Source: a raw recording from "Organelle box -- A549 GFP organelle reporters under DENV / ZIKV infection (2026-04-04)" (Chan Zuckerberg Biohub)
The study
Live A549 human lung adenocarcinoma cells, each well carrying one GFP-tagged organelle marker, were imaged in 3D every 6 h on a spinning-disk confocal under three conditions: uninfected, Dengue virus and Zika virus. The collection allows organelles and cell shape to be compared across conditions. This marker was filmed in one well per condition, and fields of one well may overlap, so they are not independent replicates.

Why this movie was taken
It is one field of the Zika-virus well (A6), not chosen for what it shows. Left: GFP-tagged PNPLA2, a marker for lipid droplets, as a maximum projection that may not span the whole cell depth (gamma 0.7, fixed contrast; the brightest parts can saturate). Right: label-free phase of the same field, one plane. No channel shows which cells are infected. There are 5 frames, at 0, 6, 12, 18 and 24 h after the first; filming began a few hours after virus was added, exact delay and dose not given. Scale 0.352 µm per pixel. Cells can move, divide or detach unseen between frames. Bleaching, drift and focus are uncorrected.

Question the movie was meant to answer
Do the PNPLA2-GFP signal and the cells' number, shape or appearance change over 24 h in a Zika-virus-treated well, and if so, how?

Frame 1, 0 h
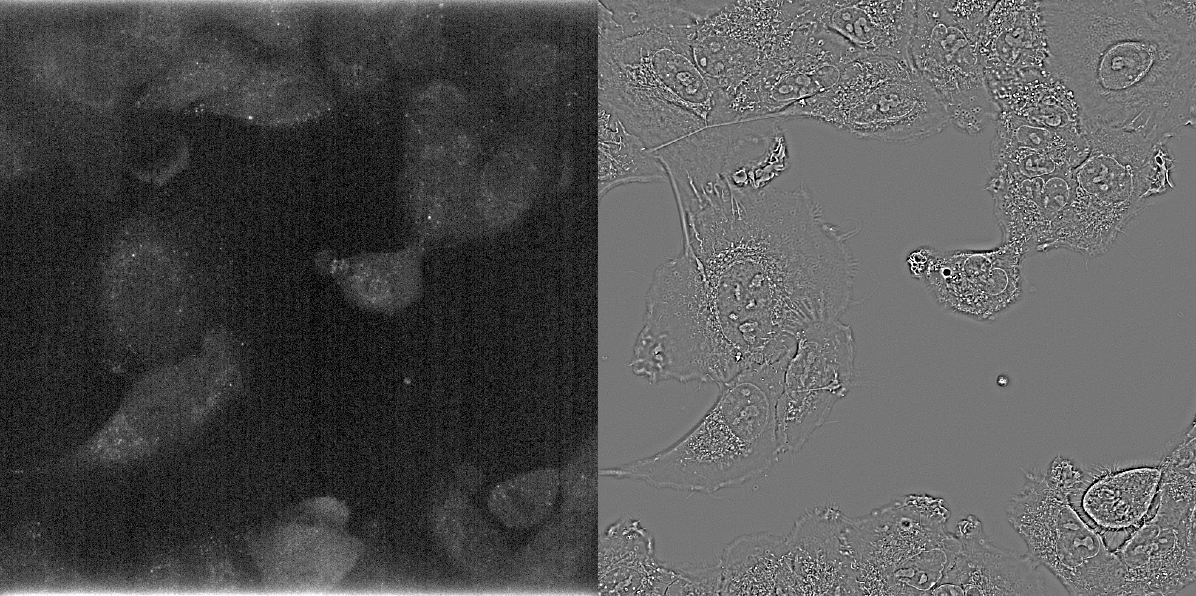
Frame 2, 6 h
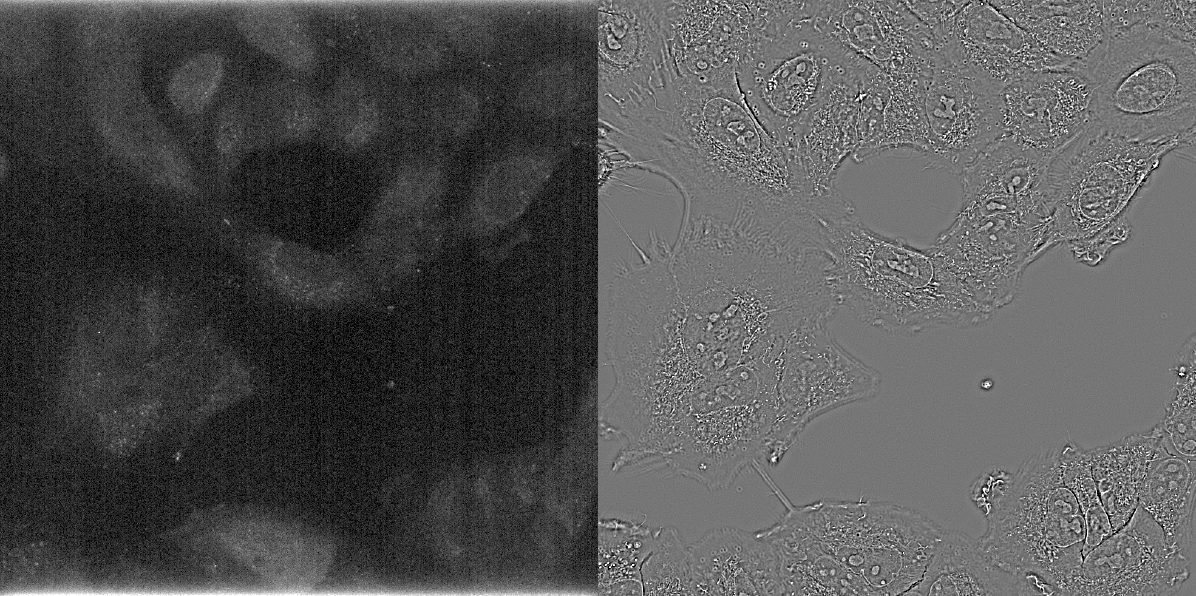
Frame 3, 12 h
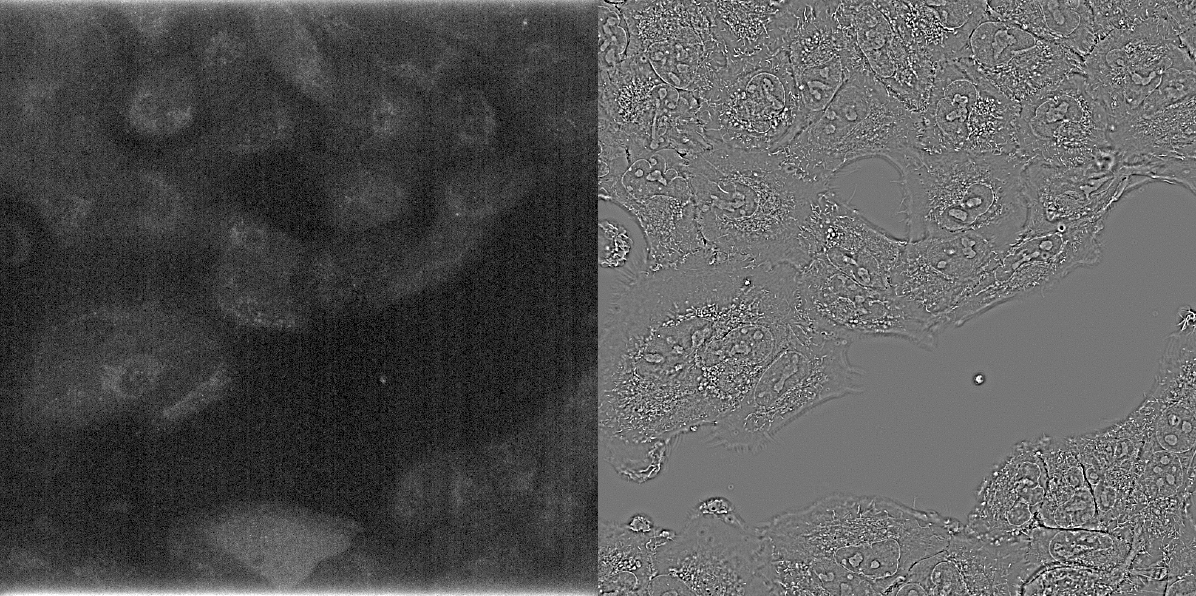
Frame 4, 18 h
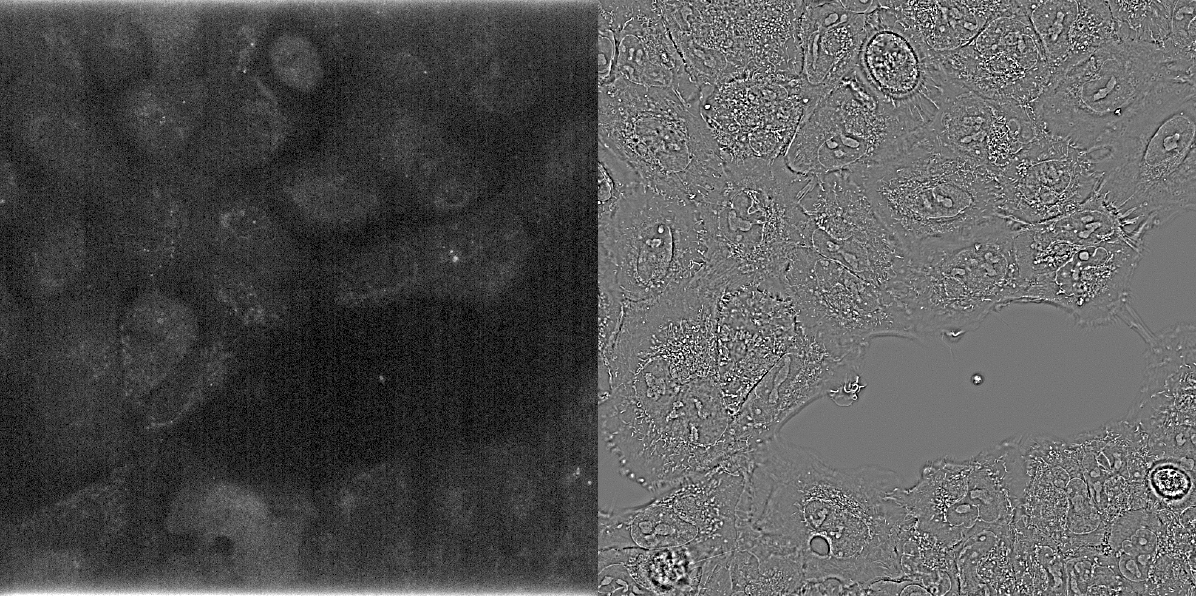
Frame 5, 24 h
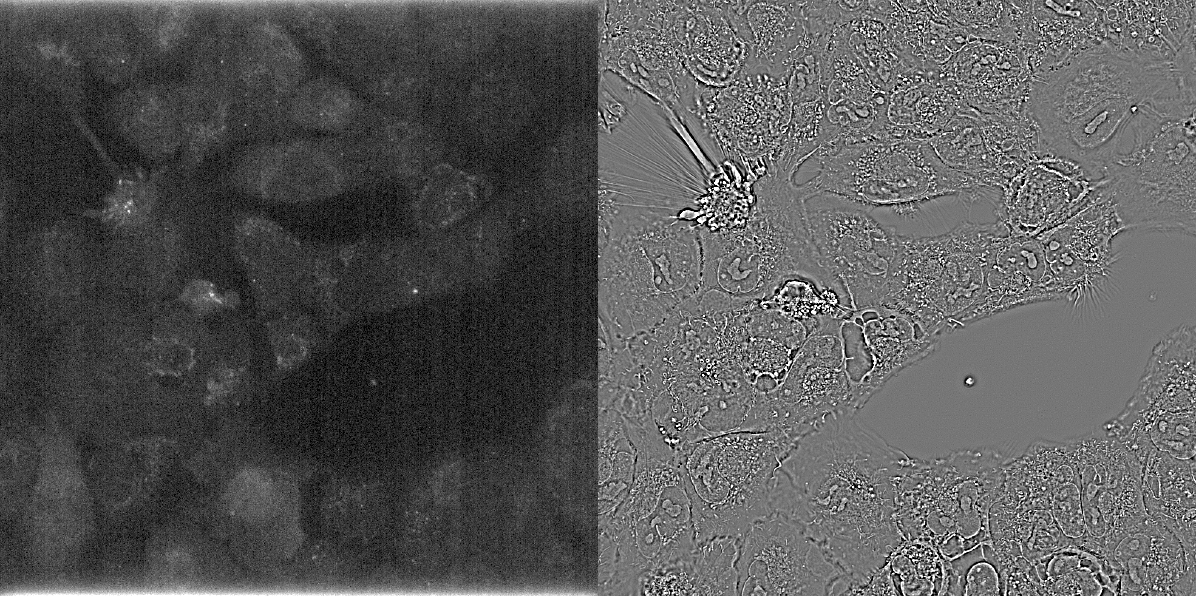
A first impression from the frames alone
PNPLA2-GFP forms rings around a granule-packed juxtanuclear zone, which in some cells sits in a nuclear hollow. Seen: the lipase is mostly diffuse with sparse puncta at 0 and 6 h, forms arcs and rings at 12 h, and forms its sharpest rings (about 9-12 µm) in attached cells at 24 h. They border a granule-rich zone, not the nucleus. Known: Zika gathers ER into juxtanuclear compartments in other cells (cited in the notes). Inference: a compact organelle mass may exclude droplets or lipase-bearing ER and push them to its rim. An ordinary Golgi/centrosome region is a strong alternative, since uninfected cells show fainter rings.

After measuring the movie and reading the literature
Lipase rings beside nuclei, also in uninfected cells
A fat-digesting enzyme forms faint rings about 8-14 µm wide beside the nucleus in some cells of a Zika-treated well, but similar rings appear in all three uninfected fields opened, so these movies do not show that the virus causes them.

Virus causation is untested here: no channel shows infection and there is one well per condition. What counts most against it is that 6 of 17 clear PNPLA2 rings are in three uninfected fields, two in each.

The rings themselves are real in the images. At 12, 18 and 24 h some cells of the Zika-well field carry a broken bright annulus of lipase signal beside the nucleus, 8-14 µm across. A ring detector finds the ones seen by eye, with strong hits 0, 0, 3, 5 and 3 over the five frames. Over all 30 frames it gives 35 strong hits, against 2 in contrast-inverted images. An unscaled detector did give 3 hits at 0 h.

Two parts of the first description change. The ring does not enclose the coarsest granules: in 17 of 17 clear rings the phase texture is coarser at or just outside the rim than inside. Two of five annuli inspected at 24 h follow a cell margin or nucleus. The nuclear hollow was judged by eye and also occurs in an uninfected cell.

The most economical reading is the ordinary centrosome/Golgi hub, an inference since no such marker was in these wells. ATGL moves through ER-export and ERGIC membranes, though not GM130 Golgi in one source, and is regulated at the Golgi.

Is the ring stronger with Zika? In absolute contrast, yes: 11 and 8 strong hits in two Zika fields, 5 in a dengue field, 3, 3 and 2 in uninfected fields. As fractional contrast, no: 17 and 23, against 32 dengue and 8, 19 and 24 uninfected. Clear rings number 6 in one Zika field but 2 in the other, the same as each uninfected field. Seven of 8 Zika rings against 3 of 6 uninfected have interiors coarser than the surroundings, which fits a fuller organelle zone, but the numbers are small. The two sharpest rings sit next to strong phase edges or vacuoles, so general stress could sharpen them. Ring hits also rise with time in uninfected fields.

The maximum projection could merge depths into a ring or misplace it against the single phase plane, so its 3D form is unknown.

The nearest paper opened shows Zika vesicles clustering at the microtubule-organising centre of A549 cells in a vimentin cage. Related work shows a toroidal compartment with Golgi on its surface or core. I found none placing PNPLA2 there. Infection, Golgi and lipid stains in the same cells would decide it.

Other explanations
1. Zika replication compartment or aggresome sharpening the hub and pushing lipase to its rim: about 15% as a contributor. Missing tests: infection marker, replicate wells (cannot be run). For: hits above 4 at 12-24 h are 11 and 8 in two Zika fields, 5 dengue, 3, 3, 2 uninfected; median rim/inside 1.53 (n=8 Zika) vs 1.36 (n=6 uninfected); Zika vesicles cluster at the MTOC in A549 cells. Against: scored as fractional contrast the excess disappears (above 0.2: Zika 17, 23; dengue 32; uninfected 8, 19, 24); unscaled, hits above 4 are 13, 11 vs 6, 6, 2, but ZIKV1 is then 2 above 5 vs uninfected 1, 1, 2; clear rings are 6 in one Zika field but 2 in the other, the same as each uninfected field. The p of 2.6e-5 treats repeated frames as independent and is not valid.
2. Stress, rounding or vacuolation from any cause: about 25%, compatible with the others. For: the two sharpest rings lie next to strong phase edges or vacuoles. Against: 12 h rings are in flat cells.
3. Visibility (focus, crowding, less diffuse GFP) for the time trend: about 25%. For: hits above 3 also rise in uninfected fields (UN3 3, 2, 3, 6, 6; UN4 1, 2, 1, 1, 5). Against: the main movie's rise is steeper.
4. Noise: rejected for strong hits by the inverted null (2 vs 35). Nuclear or cell edges do explain some hits.

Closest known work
Nearest: PMC13288479 (opened, passages read): Zika and West Nile replication vesicles cluster on one side of the nucleus at the MTOC in A549 cells, within a vimentin cage by 30 hpi. Same cell line and site; fixed cells, no PNPLA2. Left as new: only a PNPLA2-GFP ring seen live, and that is present in uninfected cells too.
PMC8699624 (opened, passages): toroidal Zika viroplasm with centrosome and Golgi MTOC closely associated; no lipase in the passages read.
PMC13517270 (opened, passages): Golgi at the compartment's surface and/or core, centrosome within the hollow core; SNB-19 cells, no PNPLA2.
PMC10754076 (opened, passages): live imaging of ER gathering into a perinuclear compartment in Zika infection; ER marker.
PMC3138737 and PMC11021197 (opened, passages): ATGL at ER export sites/ERGIC and at the Golgi without infection; no ring described in the passages read.
PMC9604050 (opened, passages): review of droplets in Zika infection; no PNPLA2 ring found in the passages.
No paper found describing PNPLA2 rings round a Zika compartment.

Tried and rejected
First detector without brightness scaling counted noise in very bright cells and gave similar totals in all conditions; replaced by one excluding bright cells. Its Zika excess holds in absolute units but not as fractional contrast. One test run printed nothing and was rerun lighter without the planned spot-clipping test, so puncta clusters can still score. Shuffled-crop grading was not truly blind, because I had seen many crops labelled, and ten candidates per movie were forced in. Radial profiles at hand-picked centres were blunt for non-circular rings. Single rings were not followed across 6 h gaps; nuclear hollows were not quantified; no focus correction.

